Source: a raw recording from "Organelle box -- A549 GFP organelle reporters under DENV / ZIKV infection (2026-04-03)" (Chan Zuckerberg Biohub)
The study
Live A549 human lung adenocarcinoma cells, each well carrying one GFP-tagged organelle marker, were imaged in 3D every 6 h on a spinning-disk confocal in two uninfected wells, one Dengue-infected well and one Zika-infected well. It is a general collection, and this field was not chosen for what it shows.

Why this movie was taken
It is one of nine Zika fields for this marker (well D6); Dengue (C6) and uninfected (A6, B6) fields allow comparison. Left: GFP-tagged MAP1LC3B, a marker for autophagosomes, as a maximum projection that may not span the full cell depth, gamma 0.7, fixed contrast, brightest parts may saturate. Right: label-free phase, one plane. Scale 0.352 µm per pixel. Four frames, at 0, 6, 12 and 18 h after the first; filming began a few hours after virus was added, exact delay and dose not given. No channel reports which cells are infected. Cells can move, divide or detach unseen between frames. No correction for bleaching, drift or focus. Fields of one well may overlap and are not independent replicates.

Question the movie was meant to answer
Do the distribution and brightness of the GFP-MAP1LC3B signal, and the cells' number and shape, change over 18 h in a Zika-exposed well, and does any change differ from the uninfected and Dengue wells?

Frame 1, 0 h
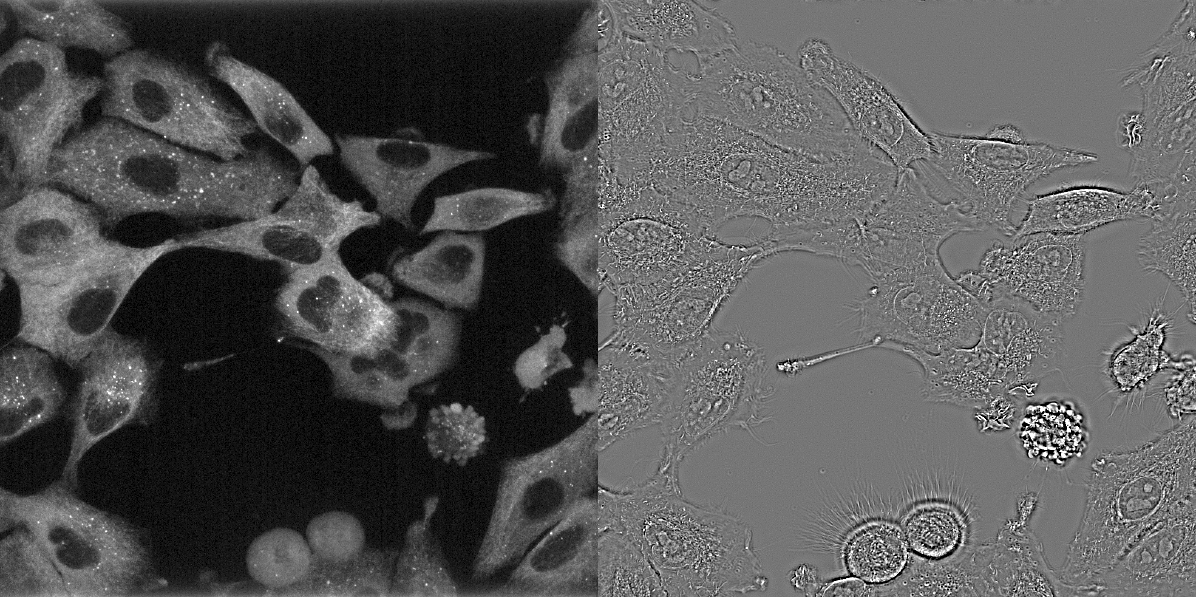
These A549 lung carcinoma cells carry GFP-MAP1LC3B, which normally cycles between a soluble cytosolic form and a lipid-linked form on autophagosome membranes. The autophagosomes enclose cargo and fuse with lysosomes, so bright dots reflect the balance between formation and clearance, and a few may be protein aggregates. In other work, Zika virus replicates on remodelled ER and triggers autophagy, for example in endothelial cells (PMC5977252). The experiment asks whether that balance, or cell survival, shifts over 18 h.

Most cells are spread and attached in a sub-confluent layer, with LC3B mainly diffuse in the cytoplasm and lower in the nuclei. The autophagosome load differs between neighbours: some hold dozens of puncta, others almost none, though dots alone do not give the rate of autophagy. In the central cluster, one cell has puncta and a bright, hazy cytoplasmic region beside its indented nucleus, and its neighbour has several nuclear lobes or nuclei, probably from an earlier faulty division.

Two touching round cells, each about 20 µm across and with retraction fibres still anchored around them, show no LC3B-poor nucleus, as expected while the nuclear envelope is open. They are probably daughters finishing mitosis, so the population is still proliferating. A nearby rounded cell covered in blebs is probably apoptotic. Two more cells beyond it are drawn in on retraction fibres without blebs, and could be rounding up, respreading or failing. Only hours after virus addition, and with no infection marker, neither the death nor the puncta can be assigned to Zika.

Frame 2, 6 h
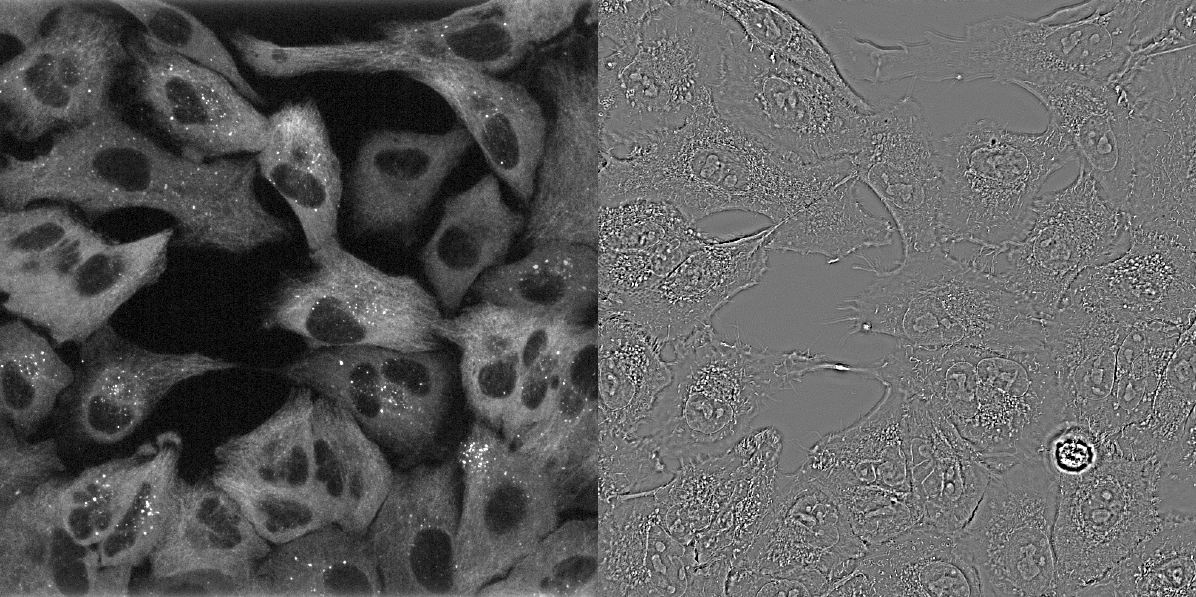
The cells have spread and migrated into most of the open ground, cutting the empty area from roughly 38% to 13% of the field, so the population shows no general loss of adhesion. The touching round pair is gone, and two flat neighbours with lobed nuclei facing each other across a straight border lie nearby. They are probably its daughters, respread after mitosis, though 6 h is too long to be certain. The two drawn-in cells are also gone, and flat cells with several LC3B-poor lobes occupy that ground.

Autophagosomes have become brighter and more clustered in some cells, while others remain almost purely diffuse. Their number has only kept pace with the larger cell area, so this is redistribution rather than a general rise. One cell, probably the multinucleate one from the central cluster, shows two large nuclei flanking a granular mass of organelles, and has gathered puncta over that mass. Autophagosomes are usually carried there to meet lysosomes, so either more formation or slower clearance would fit.

The densest cluster coincides with a small refractile sphere near where the blebbing cell lay. It may be LC3B in that cell's remains, or in a neighbour engulfing them. Zika's part in any of this remains unknown.

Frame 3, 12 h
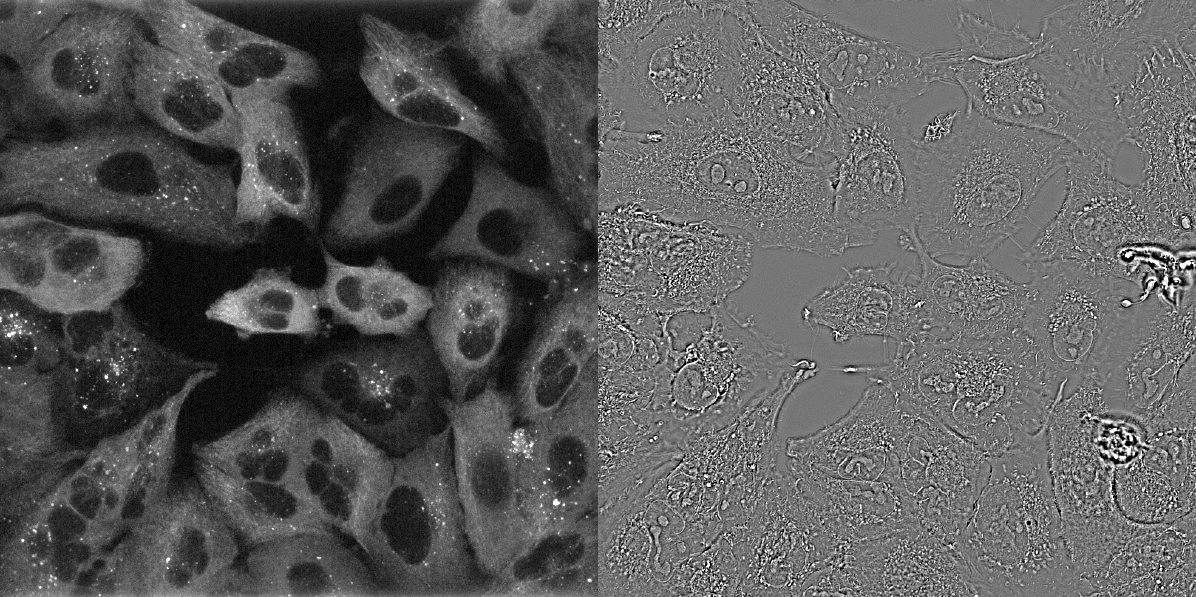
The cells keep proliferating while LC3B diverges further between neighbours. Where one large, bright cell with a single nucleus lay in the central gap, two smaller bright cells now sit side by side. They carry similar total LC3B signal, so they are probably its daughters. One has a single nuclear outline crossed by an LC3B-bearing groove, and the other has two unequal nuclear bodies beside its organelles. That suggests faulty chromosome segregation or nuclei still reassembling after mitosis.

The multinucleate cell below them has packed its LC3B into fewer, larger puncta over the organelle mass between its nuclei, while its diffuse signal has fallen by nearly half. Its total punctate signal has not risen, so a simple shift of soluble LC3B onto lasting autophagosomes does not account for the loss. Degradation, reduced expression, leakage or cell thinning remain possible. A cell across the gap is also dim and keeps many puncta. A large, smooth-walled compartment free of organelles, either a vacuole or a lacuna, has opened beside its sharply outlined nucleus, which suggests stress. Nearby cells stay diffuse, so this is not a population-wide response.

The refractile remnant has shifted by about 15 µm and its LC3B cluster has moved with it, which strengthens their association but does not prove engulfment. New irregular debris near another punctate area may mark a second death, or may have drifted in. Zika's part remains unresolved.

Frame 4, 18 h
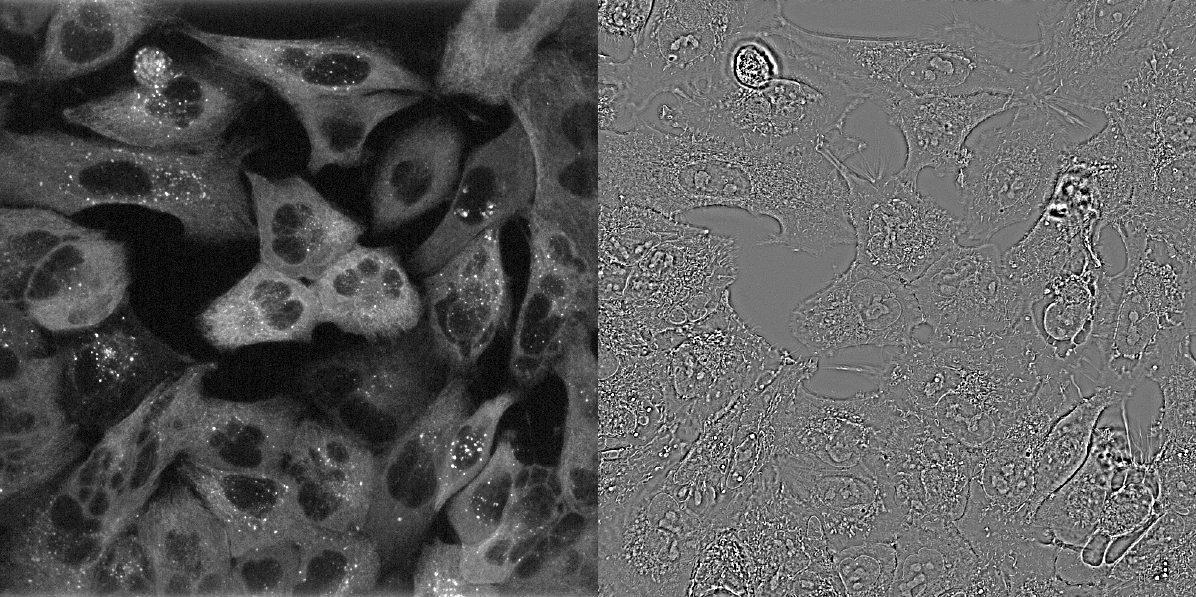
The cells on the two sides of the central gap now behave differently. The two probable daughters have spread and met a third cell, yet LC3B still outlines lobes in their nuclei. One daughter's nucleus has a clear, smooth envelope and nucleoli, so it has reassembled as one deeply folded nucleus. Unfinished reassembly is therefore unlikely. Missegregation still fits the more divided nucleus, and crowded perinuclear material could fold either. In other work, Zika replication vesicles gather on one side of the nucleus in A549 cells (PMC13288479), but nothing here identifies them, and lobed nuclei also occur in uninfected wells.

Autophagy also shifts cell by cell. The dim multinucleate cell has lost most of its bright LC3B puncta, although the organelle mass that held them remains in place, so clearance or dispersal is more likely than movement of the whole cluster. The dim cell across the gap keeps its puncta and no longer shows its perinuclear compartment. Another neighbour has narrowed, drawn in around its nucleus and filled with puncta, suggesting stress. Beside it, a cell has coarse LC3B clumps where refractile debris now lies, probably from engulfed or adhering remains. The older remnant has lost its round form and its LC3B cluster.

At the lower right, cell borders have pulled back and gaps opened, and smooth, organelle-free compartments have appeared that are not nuclei, probably vacuoles or lacunae between cells. Elsewhere a new LC3B-bright cell is round, granular and only 12-14 µm across, smaller than the earlier mitotic pair, so it is more probably dying than dividing. Most cells stay attached, and Zika's contribution remains unproven.

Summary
A549 cells keep soluble GFP-MAP1LC3B in the cytoplasm and lipidate part of it onto autophagosome membranes, so puncta reflect the balance between formation and lysosomal clearance. At 0 h the layer was sub-confluent and LC3B was mostly diffuse, with puncta varying between neighbours. A touching round pair was probably finishing mitosis, and a blebbing cell was probably dying. By 6 h cells had spread into most of the open ground, and more of them showed lobed or multiple areas lacking LC3B. At 12 h two small bright cells, probably daughters, occupied the central gap, while the multinucleate cell below had gathered its puncta and lost nearly half its diffuse signal. A cell across the gap had formed a smooth compartment beside its nucleus. At 18 h the multinucleate cell remained dim with its puncta largely gone, other cells held many puncta or coarse clumps, and retraction had opened gaps and organelle-free compartments on the lower right. A small, round, granular cell, more probably dying than dividing, had also appeared. Autophagy therefore shifted cell by cell, while most cells stayed attached.

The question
This movie answers the question partly. Puncta gather and then disperse or clear in one cell while others become punctate; across the field, puncta per cell area rise only slightly, by about a fifth. Median diffuse brightness over the cells falls by about a fifth, with bleaching and focus uncorrected. Empty ground drops from about 38% to 13% by 6 h, through spreading, probable division and perhaps immigration, and then holds, although retraction opens new gaps by 18 h.

Two uninfected fields, two Dengue fields and a second Zika field give a limited comparison. Puncta per cell area rose at least as much in both uninfected and both Dengue fields, and not in the second Zika field. Brightness fell similarly in one uninfected and both Dengue fields, but not in the other uninfected field. Lobed or multiple LC3B-poor areas also occur without virus. No LC3B change here is thus specific to Zika. Rounded or blebbing refractile cells gathered by 18 h in the second Zika field, and recognisable mitoses were absent from both Zika fields at 12 and 18 h but persisted at late times in uninfected fields. With few fields, one well per virus and no infection marker, this is only a lead.

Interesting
First, areas lacking LC3B are mostly single ovals at 0 h but often lobed or multiple from 6 h. Some are lobes of one folded nucleus, some are separate nuclei, and some at 18 h are organelle-free compartments rather than nuclei. I am fairly sure of this mixture. Uninfected fields also contain lobed nuclei, so the line or its culture may be enough, with missegregation or perinuclear compartments adding to it. Zika can cause multipolar spindles in HeLa cells (PMC5303270), but this is untested here. DNA, lamin and dsRNA or NS3 staining across all wells would test it.

Second, the central multinucleate cell dims as its puncta gather at 12 h, then stays dim as they fade at 18 h. Its punctate signal did not grow while the diffuse pool nearly halved, so LC3B was probably lost overall rather than merely moved onto puncta. Autophagic consumption, thinning or reduced expression all fit, so confidence in a cause is low. Frequent imaging with a tandem mCherry-GFP-LC3B reporter and bafilomycin would test flux.

Third, LC3B clusters coincide with refractile remains: one remnant moved with its cluster between 6 and 12 h and had lost it by 18 h, when other debris overlay coarse clumps. Neighbours may engulf dead cells by LC3-associated phagocytosis, though adhering remains could carry the signal. An uninfected field holds a similar punctate remnant, so this need not involve Zika. Confidence is low to moderate. Mixing unlabelled dying cells with reporter cells, with and without ATG16L1, would test it.

